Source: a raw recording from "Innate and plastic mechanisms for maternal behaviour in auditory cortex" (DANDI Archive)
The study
Mouse pups away from the nest emit ultrasonic distress calls, and virgin females can learn to retrieve them while co-housed with a mother and litter. The authors imaged calcium in excitatory or inhibitory neurons of the auditory cortex of female mice during tones and natural or altered pup calls, to ask how much call sensitivity is innate and how experience and oxytocin shape it.

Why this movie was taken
It is one of many recordings made at baseline, first retrieval and after 5 days of co-housing. This C57BL/6 virgin, co-housed and tested for retrieval every 12 h, had just begun to retrieve. Pitch-shifted versions of a pup call were played; sound times are not stored. In vivo two-photon imaging, one grey panel: a calcium indicator (type not recorded) in inhibitory neurons, brighter as calcium rises with firing. Imaging rate 3.9 Hz; 232 frames, 0 to 59.14 s, an excerpt (raw frames 394-627 of 980). A 3-frame running mean (0.8 s) and slight smoothing blur fast onsets; contrast is fixed. Motion and bleaching are uncorrected, so shifts can mimic brightness changes. Scale not recorded; orientation may be rotated or mirrored. The excerpt was not chosen for its content and may be uneventful.

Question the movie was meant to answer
Do inhibitory neurons in auditory cortex change in brightness while pitch-shifted pup calls are played, and if so which cells and when?

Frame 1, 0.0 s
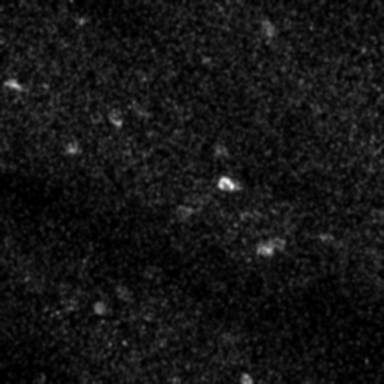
The labelled cells are inhibitory neurons of the auditory cortex, scattered among excitatory neurons that carry no label and so stay dark. In mouse cortex generally, GABA-releasing interneurons make up roughly 15-20% of neurons, which fits the dozen or so separated cell bodies here. Sound reaches them through thalamic and local excitatory inputs; when they spike, voltage-gated channels admit calcium, the indicator brightens, and the GABA they release shapes how strongly and how selectively their neighbours answer. Subtypes such as parvalbumin and somatostatin cells differ in tuning and timing, but this label does not separate them.

The recording asks whether these cells respond to pitch-shifted pup calls, in a virgin female that has just begun to retrieve, and so whether inhibition follows the natural pitch or tolerates altered versions.

At this moment one neuron near the centre is by far the brightest, with a ring of cytoplasm around a darker interior, probably the nucleus from which the indicator is excluded. A paired patch nearby, perhaps two adjoining cells, and several others are moderately bright, while most are barely above the neuropil. A single frame cannot separate high calcium from strong expression or better focus, so this is a baseline, not evidence of a call response.

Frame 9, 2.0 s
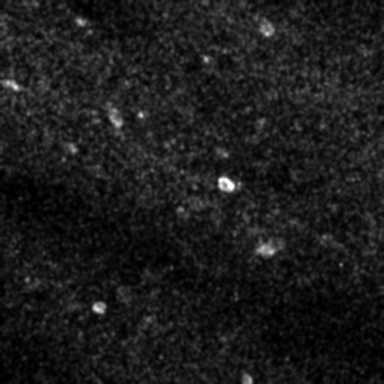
Many inhibitory neurons and the neuropil between them brighten together between about 1.3 and 2.0 s, as a shared burst of input would produce. The round cell in the lower left goes from faint to clearly bright, the neuron at the upper right strengthens, the small upper-middle, upper-left and elongated ring-shaped cells gain too, and a compact spot emerges beside the elongated one. The neuropil of the upper-left field rises by nearly half. Neuropil signal comes mostly from labelled dendrites and axons, so calcium entry driven by sound or arousal is the simplest cause of so broad a rise.

Some outlines change as well: the brightest central neuron becomes a more compact, closed ring as the extension at its side fades, and one partner of the paired patch dims. Tissue moving slightly along the depth axis, perhaps as the animal moves, may therefore add to the change without explaining all of it.

The lower-left neuron makes one of the clearest rises; a decay while its outline stays fixed would support firing. Without sound times, the event cannot be tied to a call.

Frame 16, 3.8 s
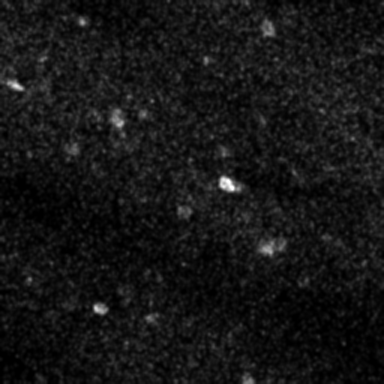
The shared brightening reaches its peak and then largely subsides, as expected if a brief drive, such as sound or arousal, ended and calcium was pumped out of the cells. The neuropil peaks near 2.6 s, more than half again above its starting level, and is almost back by 3.8 s. The small upper-left cell more than triples, and it, the elongated ring-shaped neuron and the cell at the left edge peak at about 2.6-3.1 s before dimming. The lower-left neuron peaks last, near 3.1 s, and has lost roughly half of its gain by 3.8 s while keeping a round outline. A rise and fall over about two seconds suits a short burst of firing, given indicator decay and the averaging, and it meets the decay test I set.

The central neuron does the opposite, dimming to a low at 3.1 s and recovering by 3.8 s. Inhibition from the neurons that were just active could do this, but so could a slight depth shift, since its side extension fades and returns and the paired patch regains its second partner. No call can be assigned.

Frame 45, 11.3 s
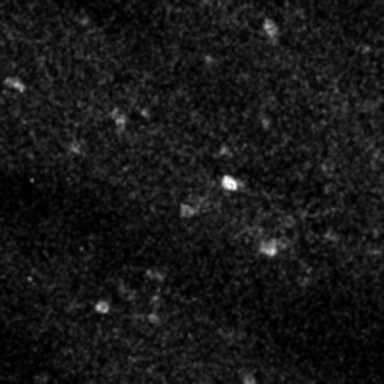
The brightest central neuron probably carries raised calcium for several seconds, then falls back. Its darker interior fills in by 5.1 s, the cell body stays intense through 10.0 s, with much of its rim at the top of the display range, and the dark centre reappears by 11.3 s. Sustained or repeated firing would do this, although a change of focal depth could also hide the nucleus. Its side extension weakens near 7.7 s and returns as a bright bead at 10.0 s, so depth is probably not constant.

The lower-left neuron loses most of its remaining brightness between 5.1 and 8.7 s, as calcium clearance after firing would predict, and partly recovers by 10.0 s.

Around 10.0 s several lower cells, including one to the right of the lower-left neuron and a faint disc above it, brighten together, then mostly dim by 11.3 s. All cells slide sideways by a fraction of a cell body between 9.0 and 10.0 s, so tissue movement probably brings these cells into view. The upper-left neuropil hardly changes, unlike in the episode near 2-3 s, which argues against a repeat of that shared drive. No call can be assigned.

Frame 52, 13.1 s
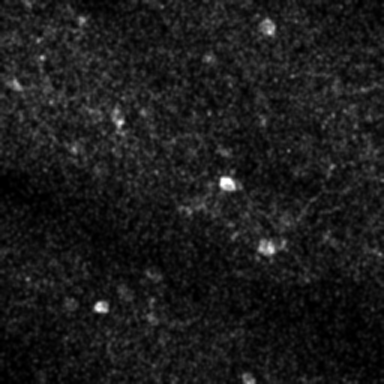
A second shared rise probably reaches the inhibitory neurons here, about 10.5 s after the one that peaked near 2.6 s. From about 12.0 s the neuropil lightens, most strongly in the upper left, where it peaks near 13.1 s roughly two-fifths above its earlier level. The lower-left, upper-right, elongated and small upper-middle neurons strengthen over the same second. The upper-left cell, which flared in the first event, now gains only modestly.

Thin, beaded processes become visible to the right of the central neuron from about 12.5 s, probably dendrites or axons of labelled cells. Calcium entering active branches could make them stand out, and so could a small change of depth. Depth probably contributes, because the cell just below and left of the central neuron breaks up into a fragment while the upper-right cell rounds out.

The central neuron's dark interior fills after 12.3 s, which firing or sectioning off the nucleus could each explain. Sound, arousal or a sound-triggered movement could drive the joint rise; without sound times it cannot be assigned to a call.

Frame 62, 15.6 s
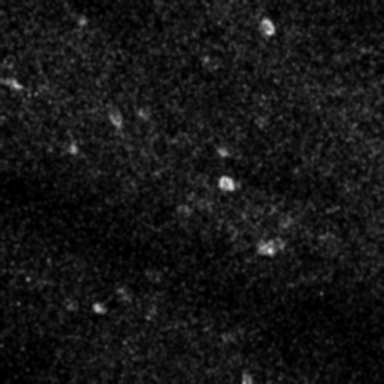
The shared rise ends here, as calcium is probably cleared from several inhibitory neurons and their branches. The neuropil falls back to its earlier level within about a second, by 14.3 s, and the beaded processes right of the central neuron fade more slowly. The lower-left neuron loses brightness mainly after 13.8 s, and the central neuron dims gradually as its dark interior reopens. Clearance after firing fits these declines, though the lower-left cell also shrinks in outline.

The elongated neuron suggests that depth drifts too: its bright spot at 13.1 s gives way to a funnel-shaped body with a stalk, probably the base of a dendrite, by 14.8 s, then to a dim ring around a dark interior at 15.6 s. The left-edge cell also shows more of an extension, so different parts of these cells are probably being sectioned.

The population does not quieten uniformly: the upper-right neuron, bright by 13.3 s, holds most of its gain, and the small cell above the central one becomes better defined. No call response can be identified.

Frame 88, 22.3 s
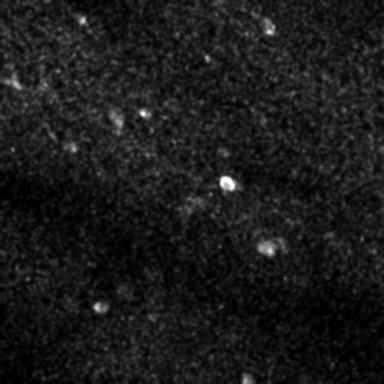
The central neuron probably builds up calcium again through renewed firing. Its rim weakens further until about 17.4 s, strengthens by about 18.9-20.0 s and is intense by 21.5-22.3 s, with the dark interior still visible. A brighter cytoplasm around an apparently unchanged nucleus fits calcium, though depth can still contribute. The slow build-up suggests repeated firing more than one brief burst.

Two upper-left neighbours make a separate, briefer rise: the small upper-left cell more than doubles between about 18 and 20 s and fades again by 21.5 s, and the left-edge cell strengthens with it, as thin processes, probably dendrites or axons, appear around them. Local shared input or a small depth change could do this. The lower-left neuron changes little apart from its outline, so the rise is not general.

At the very end the upper-left neuropil starts to lighten and the compact spot beside the elongated neuron strengthens sharply from about 21.8 s, as if another shared rise were beginning. No call can be assigned.

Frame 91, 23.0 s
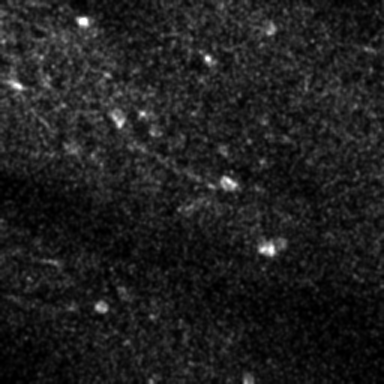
A third shared rise probably sweeps through the inhibitory neurons, about 10 s after the second, and it is stronger. Over 0.7 s the upper neuropil lightens to its highest level so far, over two-thirds above its level a second or two before, the small upper-left and upper-middle cells brighten steeply, and the left-edge and elongated neurons gain as well. The even spacing of the three events is what sounds played at a fixed interval would produce, although sound times are unknown.

A thin, beaded process emerges step by step between the central neuron and the elongated one, brightening in time with the neuropil. It may be a dendrite of either cell filling with calcium, or a passing axon. Another short process appears above the lower-left neuron, and a faint cell body surfaces below the compact spot as that spot fades. A small depth shift could uncover such structures too, and sounds do trigger brief body twitches in mice (PMC13326863).

The central neuron loses much of its intense rim as its neighbours brighten, and the upper-right neuron hardly changes. Inhibition of the central cell would fit, but so would displacement. No particular call can be assigned.

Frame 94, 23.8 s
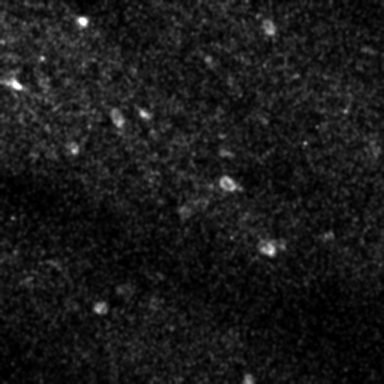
The third shared rise starts to wane, as the drive probably ends and calcium is cleared from the active neurons and branches. The upper neuropil dims only slightly until 23.6 s and then clearly by 23.8 s. The long process beside the central neuron lingers with it, breaks into fragments by 23.6 s and is fading fast at 23.8 s; at 23.3 s it can be followed almost to the tapered end of the elongated neuron, so it may be that cell's dendrite. The elongated and small upper-middle neurons dim steadily. This shared time course suits indicator decay, although tissue sliding back to its former depth would look similar.

Some reshaping favours a depth contribution: the faint body below the compact spot fades, and the elongated neuron loses its bright tip, while the spot itself stays about as bright. A diffuse cell below and left of the elongated neuron condenses.

The upper-left and lower-left neurons hold nearly steady, so cells differ in how long their calcium stays up. The central neuron stays dim, as it would if still inhibited or displaced. No call can be assigned.

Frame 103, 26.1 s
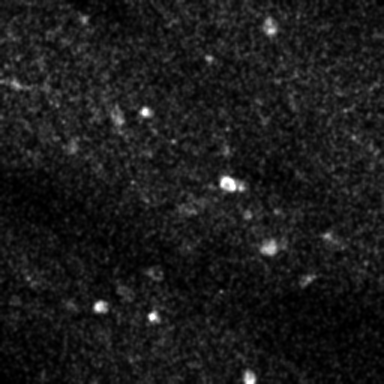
Calcium probably clears from the upper-left neurons after the third shared rise, and then a different group begins to brighten. The upper-left cell, intense at 23.6 s, fades steadily over about 2 s, and the left-edge cell loses its bright body over the same time, leaving a thin process, probably a dendrite. That gradual decline suits indicator decay. The elongated neuron opens into a ring at 24.1 s, breaks up by about 25 s and only partly re-forms, while its neighbouring spot rounds up and brightens, so depth probably changes as well.

The central neuron recovers from its low and strengthens from about 25 s until its interior fills. Its side extension becomes a bead, as at 10.0 s, so depth again confounds firing. Between 25.6 and 26.1 s the lower-left neuron, the small cell to its right and the bottom-edge cell brighten together. Shared firing is possible, but the field starts to slide sideways just then, and the small cell to the right also brightened during the sideways slide near 10.0 s. Movement, or arousal that accompanies it, may therefore explain part of this rise. No call can be assigned.

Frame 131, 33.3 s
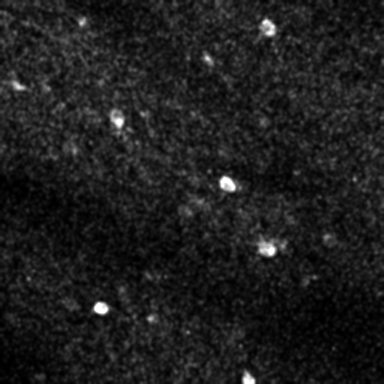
Inhibitory neurons go through two rises here, and the second fits the regular series of shared events better. During the first, the lower-left, bottom-edge and upper-right neurons peak together near 27.4 s while the whole field is displaced sideways by about a quarter of a cell body, returning by about 30 s. Movement, with the arousal or refocusing that can accompany it, may account for much of that peak.

The lower-left neuron then fades, levels off near 31-32 s and brightens sharply by 32.8-33.3 s, when the field is back in place, so renewed firing is more secure. The elongated neuron, paired patch, upper-right and small upper-middle cells strengthen over the same second, the bottom-edge cell rises again, and the upper-left neuropil lightens. This comes about 10 s after the event at 23.0 s and continues the series from 2.6 and 13.3 s, as regularly timed sounds would predict.

The central neuron dims to a more open ring by 29.7 s but refills by 31.0 s, before the others, so it is not driven in step. The compact spot fades and the central cell's extension nearly disappears by 33.3 s, so depth still contributes. Which call, if any, was played is unknown.

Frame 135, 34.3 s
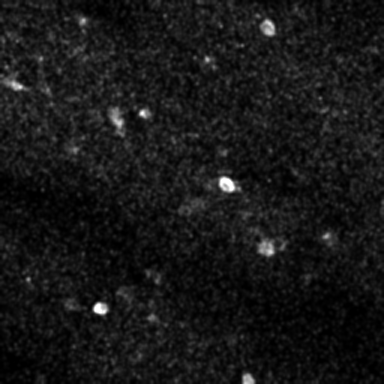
The fourth shared rise wanes over about a second, probably as its drive ends and calcium is cleared from several inhibitory neurons. The upper-left neuropil is still light at 33.8 s and falls most of the way back by 34.3 s. The paired patch fades with its position and general shape kept, and the upper-right, bottom-edge and small upper-middle cells dim with it. The lower-left neuron stays bright, losing only a little, so its calcium outlasts that of its neighbours.

Depth probably changes as well. The elongated neuron goes from a ring with a bright base to a dimmer, ragged body with a stalk, as the compact spot beside it emerges step by step. Because one fades while the other grows, the two may lie at slightly different depths, or the spot may be a neuron that responds later; either way its rise is weak evidence for the same drive. The central neuron's returning side extension and reopened dark interior, and the left-edge cell's longer process, fit a depth change too. No particular call can be assigned.

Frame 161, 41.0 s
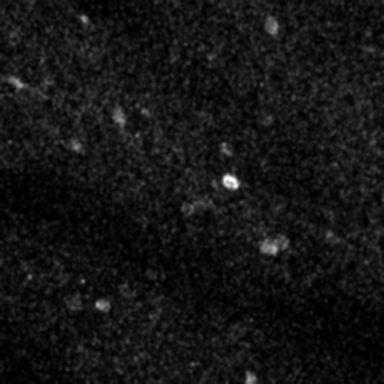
Several inhibitory neurons probably quieten over these 7 s, although the tissue also moves. The lower-left neuron declines gradually, mostly after 36.6 s, and is far dimmer by 41.0 s, so the renewed calcium rise seen at 33.3 s seems to have ended. Calcium after one brief burst usually clears faster, so firing probably tapered off, or slow defocus added to the fall; its outline also shrinks and loosens.

The elongated neuron and its neighbouring spot now fade together, with the spot nearly lost by 38.7 s, unlike their earlier exchange. Either both lose calcium or the plane reaches a third depth. The small upper-middle, upper-right and bottom-edge cells dim too.

Depth does change: the paired patch regains its second partner, a cell above the central neuron gains definition, and all cells shift sideways together by 41.0 s. The central neuron stays intense, filling near 36.6 s and later reopening, which argues against uniform bleaching or shared silencing. No call can be assigned.

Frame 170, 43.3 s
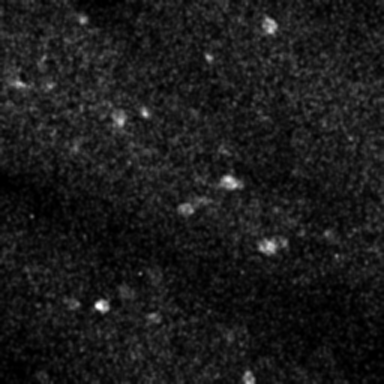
A fifth shared rise probably reaches the inhibitory neurons near the end of this interval, again about 10 s after the last, as regularly timed sounds would predict. The population stays quiet until about 42.5 s. The lower-left neuron then brightens sharply by 43.0-43.3 s with its round outline nearly kept, so renewed firing is likely there. The upper-right neuron, elongated neuron, compact spot and paired patch strengthen over the same second, and the upper neuropil lightens by about a third or more.

The tissue also moves. All cells are displaced sideways by a fraction of a cell body from about 41 s and slide back between 42.5 and 43.5 s, so movement starts well before the rise but its return overlaps it. By 42.0-42.5 s the central neuron has dimmed to an open ring and its side extension is returning, and the cell above it and the one below the elongated neuron fade, so part of the change may be refocusing. The cell below and left of the central neuron comes out as a clear ring at the same time. The even timing across five events is harder to explain by chance movement. No particular call can be assigned.

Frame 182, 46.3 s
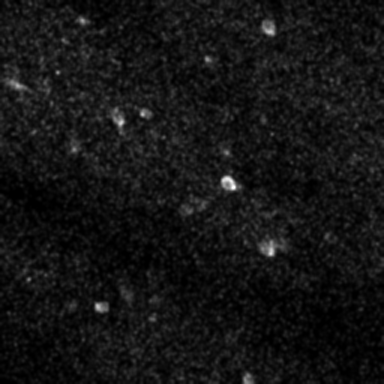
The shared drive suggested at 43.3 s probably wanes here, and calcium clears from several inhibitory neurons over about 2-3 s. The lower-left neuron fades gradually in place, with only a modest change of outline, and the upper neuropil darkens over the same period. This strengthens the case for a burst of firing near 43 s followed by indicator decay, although slow defocus could add to it.

The elongated neuron strengthens to about 43.8-44.3 s, its neighbouring spot and the small upper-middle cell to about 44.3-44.8 s, and all three are dimmer by 46.3 s. Because the elongated neuron and spot overlap in brightening rather than trade places, firing is plausible, but the former also sharpens into a ring with a stalk.

Depth still changes: by 43.8 s the central neuron becomes compact and intense as its side extension largely disappears, and its dark interior reopens by 45.3 s. The cell below and left of it breaks up, and the paired patch reshapes. No call can be assigned.

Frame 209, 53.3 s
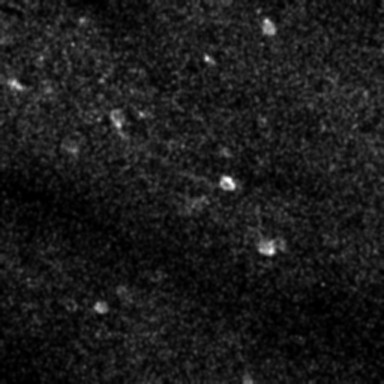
The central inhibitory neuron probably goes through another calcium rise of its own, unlike the joint rise seen near 43 s. Its open ring at 47.6 s strengthens and largely fills by 49.7-51.2 s, then dims and partly reopens by 53.3 s. Repeated firing followed by calcium clearance would do this over several seconds, although sectioning the cell off its nucleus could look similar. The lower-left neuron, already dimmer by 47.6 s, shows no comparable rise.

A small, brief rise does pass through other cells near 48 s: the elongated and upper-right neurons brighten and the neuropil lightens slightly before all fade again. It falls between the regular events, so shared excitation or arousal can probably occur without them.

Between 52.5 and 53.3 s the next shared rise seems to begin, again about 10 s after the last. The elongated neuron returns as a ring with a stalk, the small upper-middle cell and paired patch strengthen, and the upper neuropil lightens. A faint process reappears between the central and elongated neurons, as near 23 s, and could reflect calcium in an active branch or a small depth change. No particular call can be assigned.

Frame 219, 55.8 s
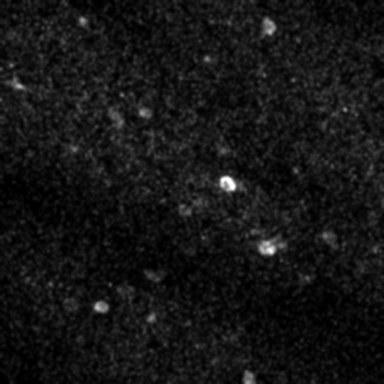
The sixth shared rise peaks near 53.8-54.0 s and fades within about a second and a half, completing a series spaced about 10 s apart. The upper-left neuropil lightens by some four-fifths, and the small upper-left cell more than triples, with the left-edge cell rising strongly, much as near 2.6 and 23 s. The beaded process reaches a bright bead beside the central neuron, which makes that cell a plausible owner, and a second process appears below it. Branches and neuropil brighten and fade together, as calcium in active dendrites and axons would, though a repeatable twitch of the tissue could also bring them into focus.

The central neuron dims sharply, to its lowest near 54.3 s, and regains an intense rim by 55.3 s. It also dimmed near 3.1 and 23-24 s, each time the upper-left cell flared. Inhibition by the active neurons could cause this; displacement remains possible.

From 54.5 s the elongated neuron loses its ring and stalk while the compact spot peaks near 55.0-55.3 s, and faint bodies surface beside the paired patch and near the lower-left neuron, so depth probably contributes. The lower-left neuron brightens only a little. No particular call can be assigned.

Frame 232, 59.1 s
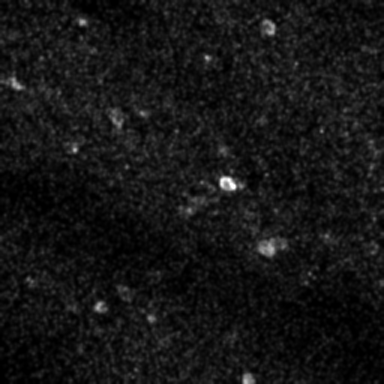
The inhibitory neurons are probably displaced briefly near 58 s, perhaps as the animal moves, while calcium may also be falling in some. The central neuron keeps an intense rim until 57.3 s, collapses to a dim, blurred disc by 58.1 s, then regains a bright ring by 59.1 s. Calcium clearance alone should have left a fainter ring around its dark interior, and the field also slides sideways slightly at this moment, so losing the ring points to movement. The upper-right and small upper-middle cells fade and recover at about the same time, while the cell above the central neuron gains definition. The neuropil shows no shared rise, so this displacement differs from the regular events.

The lower-left neuron also dims by 58.1 s but does not recover with them, so its small rise near 55 s has ended, although it looks less compact. The compact spot shrinks and the elongated neuron sharpens.

Across this excerpt the shared rises at about 10 s intervals, clearest in the neuropil, elongated and small upper-middle neurons, are the best candidates for responses to sound. Without sound times, no response to a particular call can be established.

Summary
Inhibitory neurons of the auditory cortex receive thalamic and local excitatory input. Spiking admits calcium, which brightens the indicator, and the GABA they release shapes how neighbouring neurons answer sound. Here a sparse, mostly dim population and the neuropil between its cells brightened together six times, peaking near 2.6, 13.3, 23.0, 33.3, 43.3 and 53.8 s, about 10.2 s apart. Most of these events rose over about a second and faded within one to two, though that near 43 s lasted longer. The elongated and small upper-middle neurons joined every event. The small upper-left cell flared mainly near 2.6, 23 and 54 s, and the lower-left neuron rose most clearly near 3, 13, 33 and 43 s. Fine processes appeared in several events, most clearly near 23 and 54 s. The central neuron brightened on its own schedule and dimmed when the upper-left cell flared. Sideways slides of the tissue near 10, 26-30, 41-43 and 58 s, and probable depth changes, account for part of the rest, including some of the lower-left neuron's peak near 27.4 s.

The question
The movie answers this partly. Inhibitory neurons do change brightness, and their shared rises recur so regularly that sounds played at a fixed interval are the most likely trigger. A recording from another female at the same stage, with the same kind of stimulus, shows neuropil rises with the same spacing and at matching frame counts; a second recording of this animal shows the rhythm weakly, and one from a third female does not show it. Sound times are not stored, so this remains an inference. The best candidates are the elongated and small upper-middle neurons and the neuropil, followed by the upper-left, left-edge and lower-left neurons (for example 22 versus 23 s and 42.2 versus 43.8 s). The central neuron shows no consistent rise. A sound-triggered twitch that shifts the tissue could contribute. Preference among pitch versions cannot be judged, and apparent silence in dim cells does not establish unresponsiveness.

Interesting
1. The six events differ: the upper-left cell more than doubled near 2.6, 23 and 54 s but rose much less near 13, 33 and 43 s, when the lower-left neuron rose by over half. Different pitch versions may recruit different inhibitory neurons. Confidence is low with six events. Sorting motion-corrected traces by the stimulus played would test this.

2. The central neuron dimmed near 3, 23-24 and 54 s as the upper-left cell flared. Inhibitory neurons also inhibit one another, so active cells may suppress it, or a small displacement may hide it. Confidence is low. Volumetric imaging with a calcium-independent fluorophore, and later staining for parvalbumin and somatostatin, would separate these.

3. The joint rises may mix hearing with arousal and movement. In mice, tones can trigger brief whisker movements like those that accompany whole-body twitches, and auditory cortical activity reflects such movements (PMC13326863); arousal also alters somatostatin cells there, more subtly than in parietal cortex (PMC10216262). The regular timing is fairly certain, the cause is not. Record whiskers, running and pupil size together with sound, including silent trials.

